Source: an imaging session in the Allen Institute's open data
# A quiet visual cortex neuron gets its largest bursts of input while the mouse rests

A neuron in the visual cortex might be expected to receive its strongest excitation when something appears on the screen. For the neuron described here, a drifting grating raised the glutamate signal on the dendrites by about 15%, averaged over two seconds. The highest peaks came when the mouse had been sitting still for tens of seconds. Glutamate then arrived on all the imaged branches at once, in volleys about 50 milliseconds long that reached up to nine times the average level. The volleys were not timed by the pictures, and the cell body seldom answered them strongly. One input did the opposite of the others.

These observations come from one cell, in one mouse, during one hour. They show what the familiar change from active to resting cortex looks like from the receiving end.

## The cell and the experiment

An excitatory neuron in the upper layers of primary visual cortex collects thousands of synapses, from its neighbours, from layer 4, and from the thalamus and other cortical areas. Each excitatory synapse releases glutamate when its axon fires, though not every time. Watching glutamate along a dendrite therefore samples the population of cells that talk to this neuron.

The cell body lay 137 µm deep. That depth and the spiny dendrites suggest a pyramidal cell of upper layer 2/3. It carried a red calcium sensor, RCaMP3, to report its firing, and a green glutamate sensor, iGluSnFR4f, to report its input. The glutamate sensor can detect single vesicles and fades with a time constant of about 26 ms (Nature Methods, 2025; PMC12904790).

Ten short strips of dendrite were imaged about 120 times a second in two planes, 8 µm apart in depth. They held 157 input sites, counting spots within 1 µm of each other as one. A site is probably one synapse or a few, and some may lie on passing dendrites of other cells. "Pooled input" below means the average glutamate signal over the sites of a plane; it includes some noise, so its ratios are not release rates. It refers to the lower plane unless stated, because that plane was recorded throughout. The upper plane, with the cell body, gave 45 minutes and missed about half of the running.

The mouse, a 15-week-old wild-type male, was head-fixed on a wheel with no task. For 64 minutes it watched drifting gratings in eight directions, three natural film clips, shuffled versions of the clips, and "zebra noise", a five-minute movie of shifting stripes. Each grating appeared 20 times and each movie five times. The mouse ran for half the session, at a median of 35 cm/s. "Long rest" means stillness more than 30 seconds after the last run, and totalled 14 minutes.

## The volleys of rest

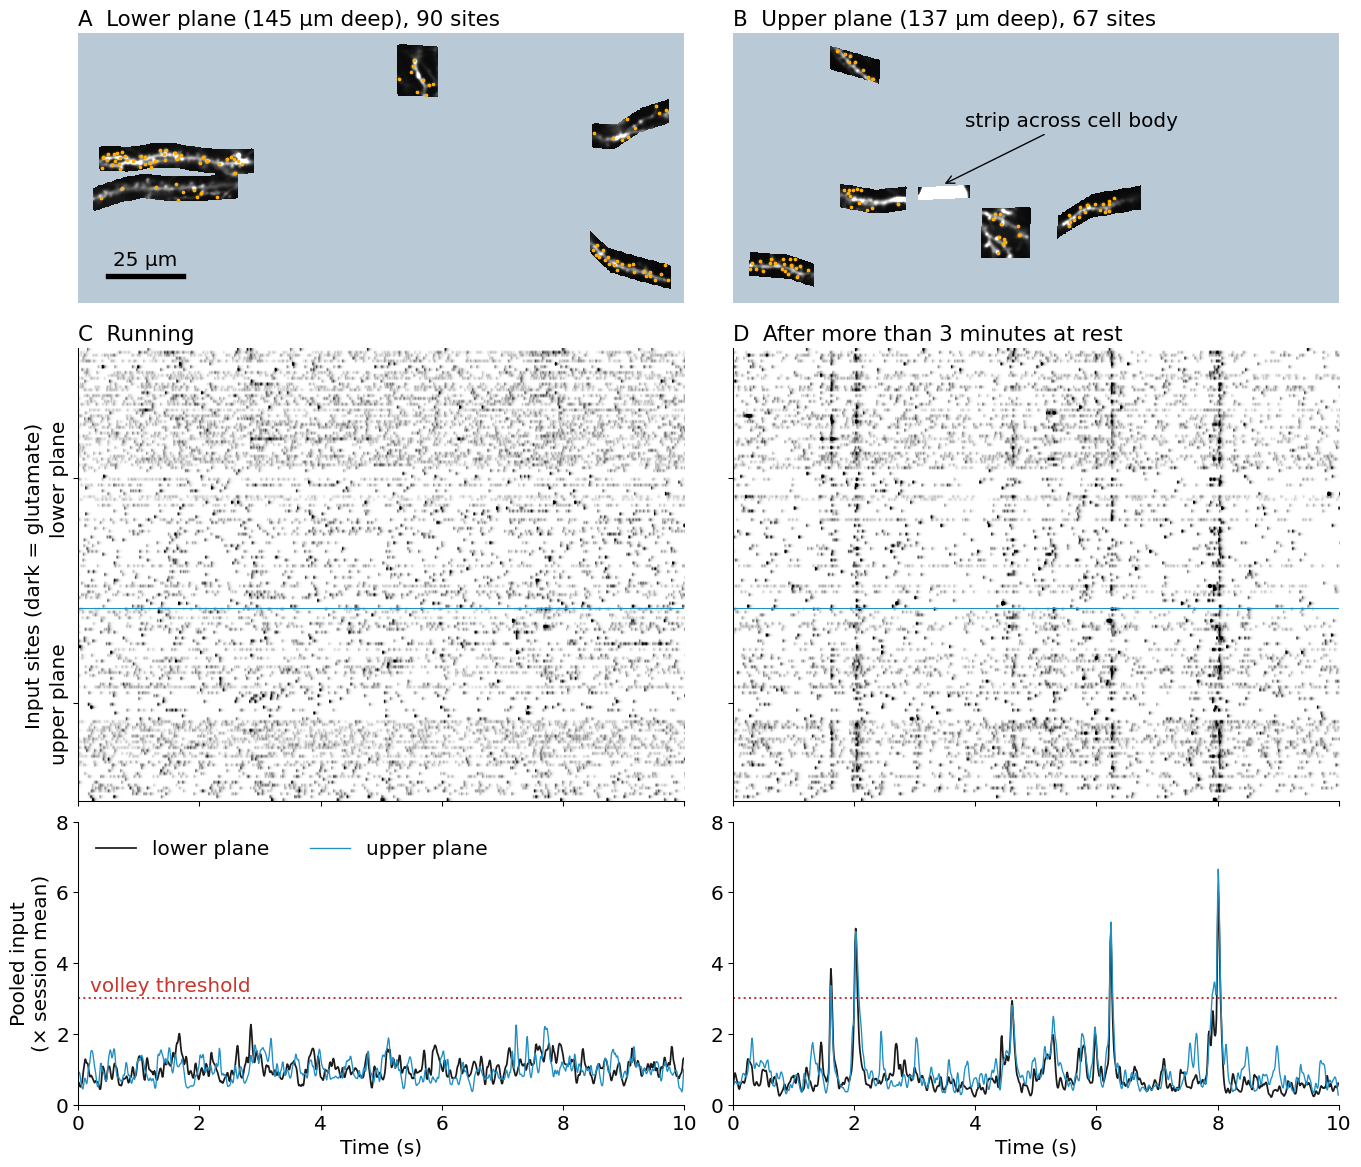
*A, B: the imaged dendrites, with input sites in orange. C, D: ten seconds of glutamate at every site, with the pooled input below. A film was playing in both examples; D is an unusually active stretch.*

**1. The whole sampled tree is excited at once.** Pooled input exceeded three times its session mean on 99 occasions, which are called volleys here. The median volley reached 3.6 times the mean and the largest 8.9 times. The same sites with their relative timing scrambled never reached 2.5, so volleys are not chance coincidences.

The upper plane gives an independent view, through a separate scan path and on other stretches of dendrite. Its pooled input passed twice its mean in 91 of the 97 volleys for which it was recorded, against 5% of random moments in long rest. The two planes peaked within 10 ms of each other. The average volley was 49 ms wide at half height. Part of that width is the sensor's own decay, so the release itself must be briefer.

In a typical volley 34% of sites were strongly active, meaning within the top 5% of their own resting signal. The largest share was 72%. Membership was broad: 146 of the 157 sites joined more often than chance. How many truly sat out is unclear, since the typical share was 52% among the brightest third of sites and 19% among the dimmest.

Brain movement is an unlikely explanation. The wheel was still for 96 of the 99 volleys, and the bright green fluorescence of the cell body rose by only about 3% during them. Glutamate spilling over from synapses on neighbouring cells cannot be excluded, and would inflate the share of sites taking part.

The probable mechanism is a brief burst of firing in the surrounding network, amplified by the excitatory connections among cortical cells. A burst relayed from the thalamus would look similar, since the sensor does not reveal where an axon comes from.

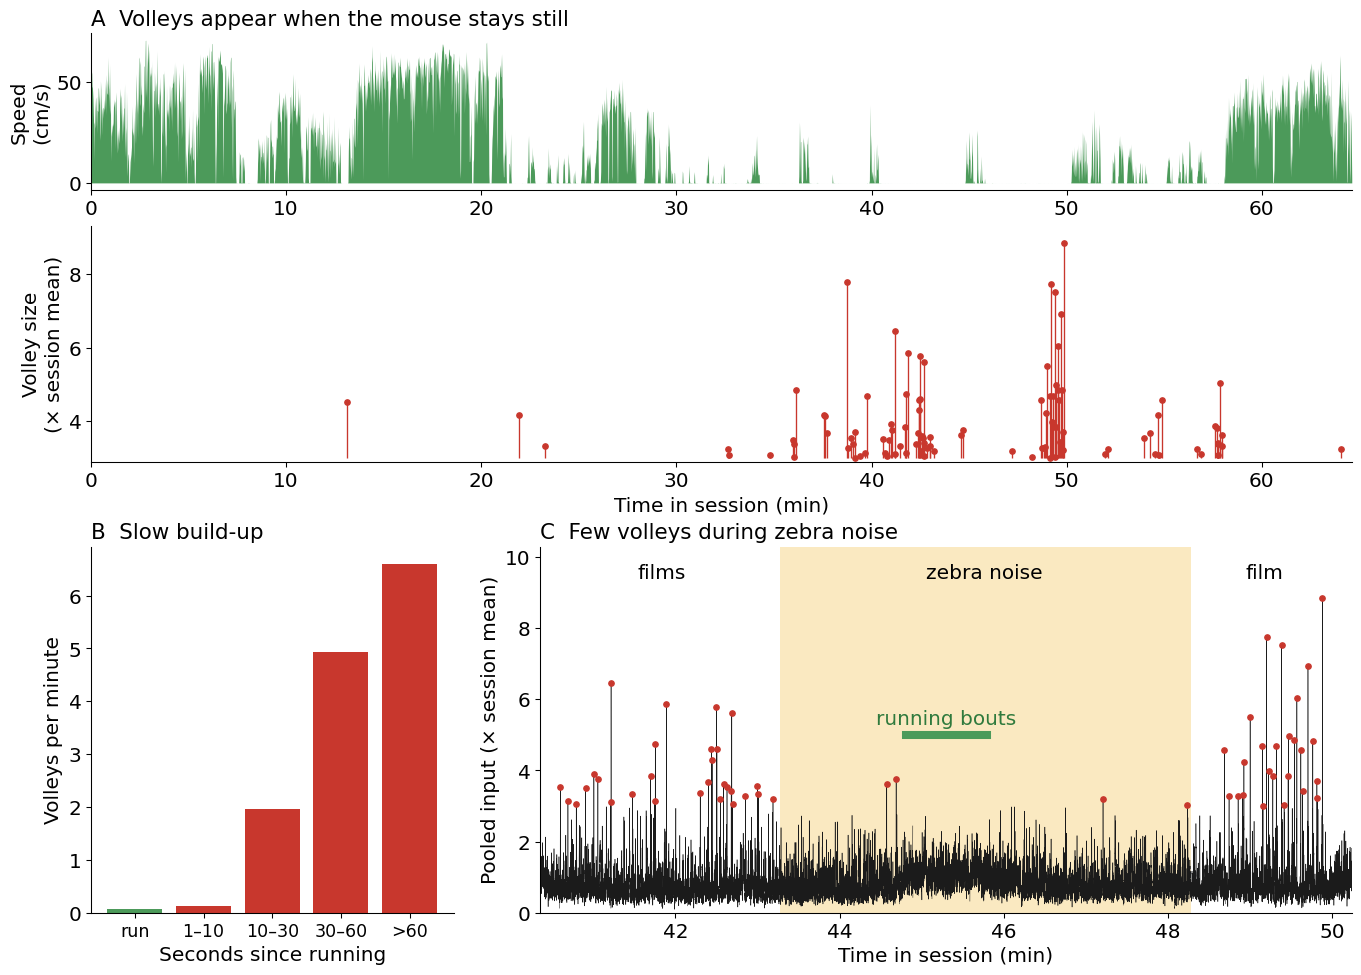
*A: running speed and every volley of the session. B: volley rate against time since the last run. C: two long rests, the first spanning the start of zebra noise and the second its end.*

**2. Synchrony builds over tens of seconds of stillness, while average input falls.** Thirty-two minutes of running contained just 2 volleys. Stopping was not enough to bring them on: in the first 10 seconds of rest they came at 0.1 per minute. The rate rose to 2.0 per minute between 10 and 30 seconds, 4.9 between 30 and 60 seconds, and 6.6 after that. The two longest rests supplied more than half of all volleys.

Nearly all the long rests fell in the second half of the session, so elapsed time is a rival explanation. But within minutes 30 to 58 alone, long rest held 82 volleys in 13 minutes, while running and the first ten seconds after it held 2 in 8.5 minutes. Volleys also all but vanished when the mouse resumed sustained running at the end.

The glutamate signal was higher on average in running than in long rest, by 32% in the lower plane and 13% in the upper. That size is uncertain, because the planes disagree and small shifts of focus could contribute. The change in coordination was clearer. The mean correlation between two sites in different planes rose from 0.012 during running to 0.055 in long rest. It was still 0.034 with the volleys left out, so they seem to be the largest members of a continuous range of shared fluctuations. Counting all peaks above twice the mean, long rest had only about double the rate of running.

Other work shows that arousal-related transmitters such as noradrenaline reduce cortical synchrony, and that astrocytes help to restore it in mouse visual cortex (Reitman and colleagues, 2023; PMC10089924). The slow build-up here fits arousal draining away well after the legs have stopped. No pupil or brain-wave measurement was available, so the mouse may have been drowsy or even briefly asleep.

**3. The pictures do not time the volleys, but one stimulus seems to hold them off.** Eighty-one volleys occurred during intact or shuffled films. On the other showings of the same frames, pooled input was 1.00 times its mean, against 0.99 in the surrounding seconds. Those frames had no special power to excite the cell.

The kind of stimulus nevertheless seemed to matter. In long rest, volleys came at 8.3 per minute during films and 1.1 per minute during zebra noise. By luck, the stimulus changed in the middle of each of the two longest rests. When zebra noise began, the rate fell from 10.7 to 1.3 per minute, although the mouse stayed still. When the noise ended, the rate rose from 1.0 to 12.8. The upper plane showed a weaker contrast, 9.9 per minute in films against 4.4 in zebra noise. Average input shifted by only about 6% or less at either switch.

A plausible reading is that continuous, effective visual drive keeps local excitatory and inhibitory cells engaged, so the network cannot fall quiet and then ignite together. Alternatively, the stripes simply roused the mouse. Both switches belong to a single showing of the noise, and gratings did not suppress volleys (6 in 48 seconds of long rest), so this result is provisional. It also remains open whether volleys need some visual background. Only 38 seconds of long rest had a grey screen, and they held one volley.

## What vision adds

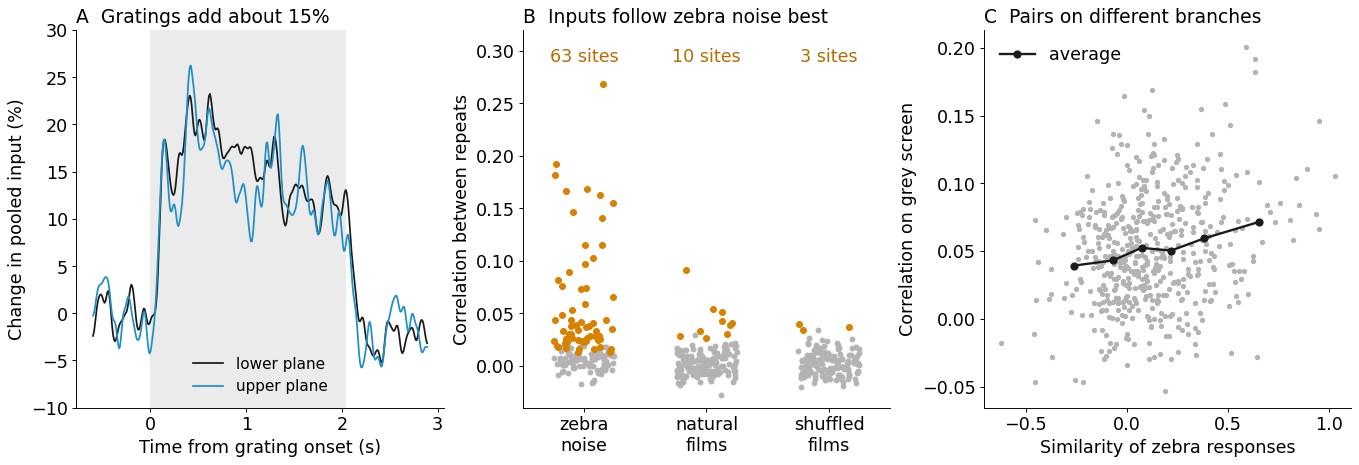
*A: pooled input during gratings (shaded). B: how well each site repeats its response, with significant sites in orange. C: pairs of sites that respond alike are slightly more correlated when the screen is grey.*

**4. Visual input is modest, and follows zebra noise far better than natural films.** Gratings raised pooled input about 95 ms after onset, by 16% in the lower plane and 14% in the upper, averaged over the two-second presentation. In total that is about as much extra signal as one volley brings. Of the 157 sites, 73 were excited and 3 suppressed. Only 11 distinguished significantly among the directions, and pooled input had no significant preference.

The surprise lay in the movies. Zebra noise drew a repeatable response from 63 sites, natural films from 10, and shuffled films from 3. The correlation between two showings averaged 0.027, 0.004 and 0.003 respectively. Even for zebra noise, only 12 sites exceeded 0.1 and the best reached 0.27. These figures include imaging noise and failures of release, so they understate the reliability of the cells sending the signals.

Zebra noise lasted longer than the films and coincided with more running, but neither fact explains its advantage. Three-minute portions, equal to the total length of the natural clips, still engaged 50 to 53 sites. During running alone, repeatability was 0.039 for zebra noise and 0.011 for natural films. Perhaps stripes keep sweeping strong edges through every receptive field, whereas a film may leave a given patch of the scene dim or unchanged for seconds. That is a guess: the images were not available for comparison, and the films were also drawn at a larger size. Intact films drove few sites, so the failure of the shuffled ones says little about sensitivity to natural structure.

Running appeared to strengthen the visual signal. Take the 44 zebra-responsive sites of the lower plane and the same stretch of movie. Two running showings correlated at 0.10, a running and a resting showing at 0.04, and 38 of the 44 sites followed this pattern. However, the comparison depends on one resting showing, and running did not consistently enlarge the grating response.

**5. Ongoing activity carries a faint trace of visual preference, but volleys recruit broadly.** Among the 37 sites with the clearest zebra responses, pairs that responded alike also tended to be active together in the brief grey intervals around gratings. Across 518 pairs on different strips, too far apart to share light or glutamate, the two measures correlated at 0.24 (p ≤ 0.001 against shuffled sites). The relation weakened to 0.16 but survived once the fluctuation common to all sites was discounted.

Cells with similar responses are preferentially connected in mouse visual cortex (Nature, 2025; PMC11981947), and such wiring, or one axon contacting two branches, would make sites fluctuate together without a stimulus. There was no sign that similar inputs cluster tightly on this cell. Sites within 5 µm of each other were no more alike than sites over 15 µm apart on the same strip (similarity 0.22 and 0.21), though only 20 close pairs were available.

Volleys were less selective. How many times over a site's signal grew in a volley was almost unrelated to how well it followed zebra noise (rank correlation 0.08), and weakly related to its grating response (0.28). Fifty-eight sites responded to nothing shown, yet 47 of them joined volleys, though about half as often as the responsive sites. They should not be counted as a non-visual class. A visual response was detected at 49 of the 52 brightest sites and at only 17 of the 53 dimmest, which suggests that many weak responses were simply missed.

## The output, and one exception

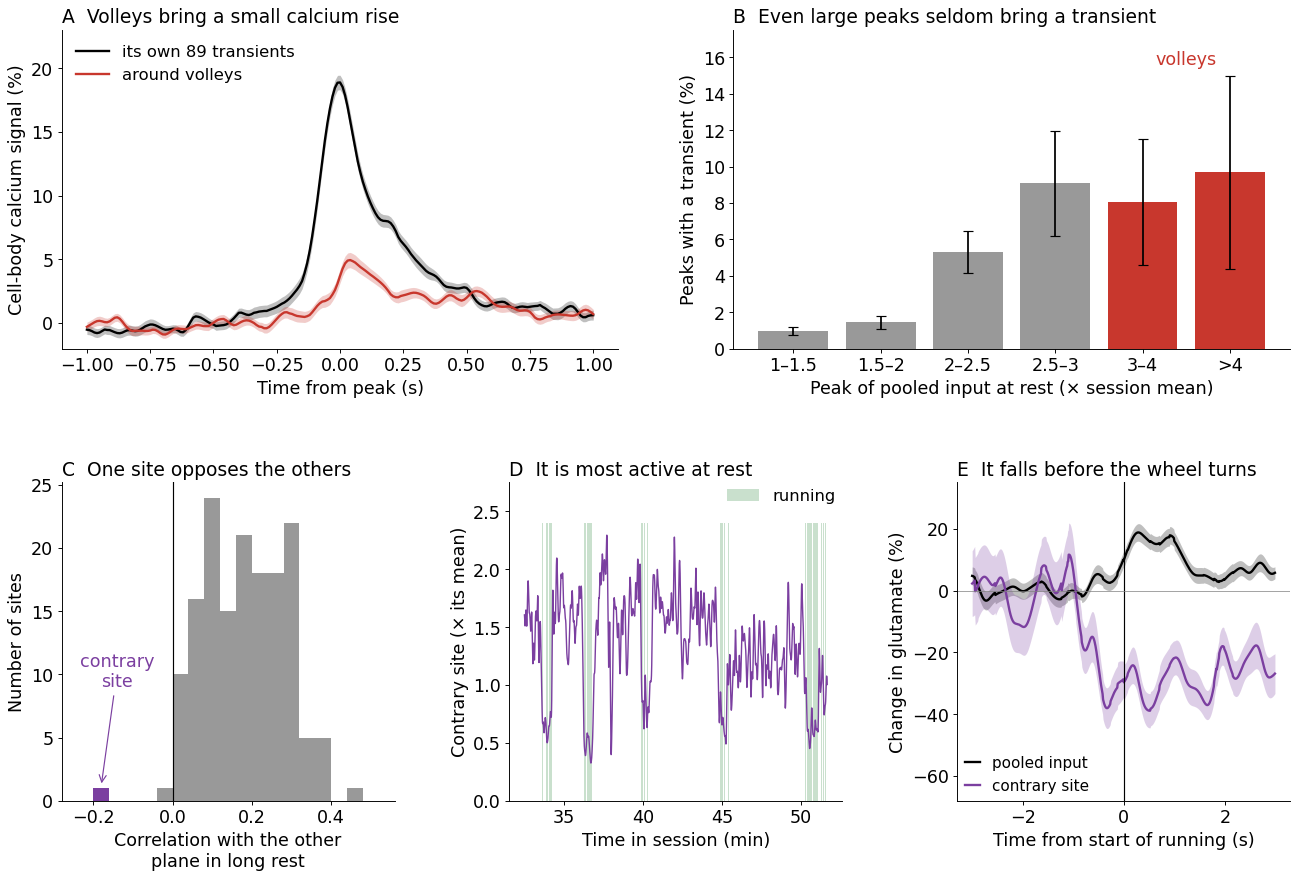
*A: calcium in the cell body around its own transients and around volleys. B: how often input peaks of each size came with a transient. C to E: the one site that opposes the others. Bands and whiskers show standard errors.*

**6. The cell body is most active at rest, yet seldom answers a volley strongly.** Once green light leaking into the red signal was subtracted, it showed 89 clear calcium transients in 45 minutes, averaging about 19% at their peak. They came at 2.6 per minute in stillness and only 0.8 during running, when average input was highest. It had no detectable response to gratings and no significantly repeatable response to zebra noise.

Its activity was related to the measured input. In the quarter second before a transient peaked, pooled input was 36% above its level a few seconds earlier, and it was raised before 75 of the 89 transients. But the typical accompanying peak was only 2.1 times the session mean, well short of a volley.

Conversely, 8% of volleys were accompanied by a clear transient, about seven times chance, or 19% if fainter transients are counted. The odds rose from about 1% for small input peaks to 9% just below volley size, and then seemed to level off. The twelve largest volleys, all above five times the mean, produced one clear transient between them. Most volleys did leave a small calcium rise, about 5% on average, a quarter of a transient. It could reflect a spike or two, or stray light from surrounding tissue.

One likely explanation is that a network burst recruits inhibitory cells along with excitatory ones, so the neuron is restrained at the moment it is most excited. Elsewhere in mouse sensory cortex, superficial excitatory cells are known to sit at hyperpolarised voltages and fire little (PLoS One, 2023; PMC10263341). Inhibition in awake cortex also acts largely by shunting, which makes excitatory currents less effective (Neuron, 2023; PMC11913778). Neither inhibition nor voltage was measured here. The calcium sensor may miss single spikes, and a cell expressing two sensors may be unusually quiet, so the safe conclusion is that volleys seldom cause strong firing in this cell.

**7. One input runs against the rest of the network.** In long rest, 154 of the 157 sites correlated positively with the pooled input of the other plane, with a median of 0.17. Two were at zero. The remaining site correlated at −0.17, and was negative in every one of the 13 rests longer than 30 seconds. Its signal dropped by about a quarter during volleys. It had no detectable visual response, and it was twice as active in long rest as during running, the strongest preference for rest of any site.

It also changed ahead of running. Across 54 starts, its signal fell by 31% in the last half second before the wheel turned. Pooled input barely anticipated the start: it changed by a few percent in that half second, then rose by 18% in the next. The early fall held for the 33 starts with no preceding twitch of the wheel, though changes of posture could precede wheel movement.

A shift of focus might dim one site during running, but would hardly produce fast opposition to the other plane in a resting mouse. The site more probably reports an axon whose parent cell fires at low arousal and slows when the local network bursts. Its origin is unknown. The main visual relay of the thalamus is not an obvious candidate, since most of its relay cells become more active with arousal (Cerebral Cortex Communications, 2021; PMC8152899). A single example, found after the fact, says little about how common such inputs are.

## What this cell suggests

More excitation on average did not mean more synchrony or more output. Running apparently brought the most glutamate, spread evenly in time and more faithful to the stimulus, yet the cell body was then at its quietest. Long rest brought less glutamate, with part of it packed into brief volleys shared across the tree, and over three times the rate of calcium transients.

One guess is that coincident input helps this neuron fire, but that inhibition grows with the largest bursts and caps their effect. Recording its voltage during a volley would test that, by showing whether the cell is barely depolarised or is driven close to threshold and held there.

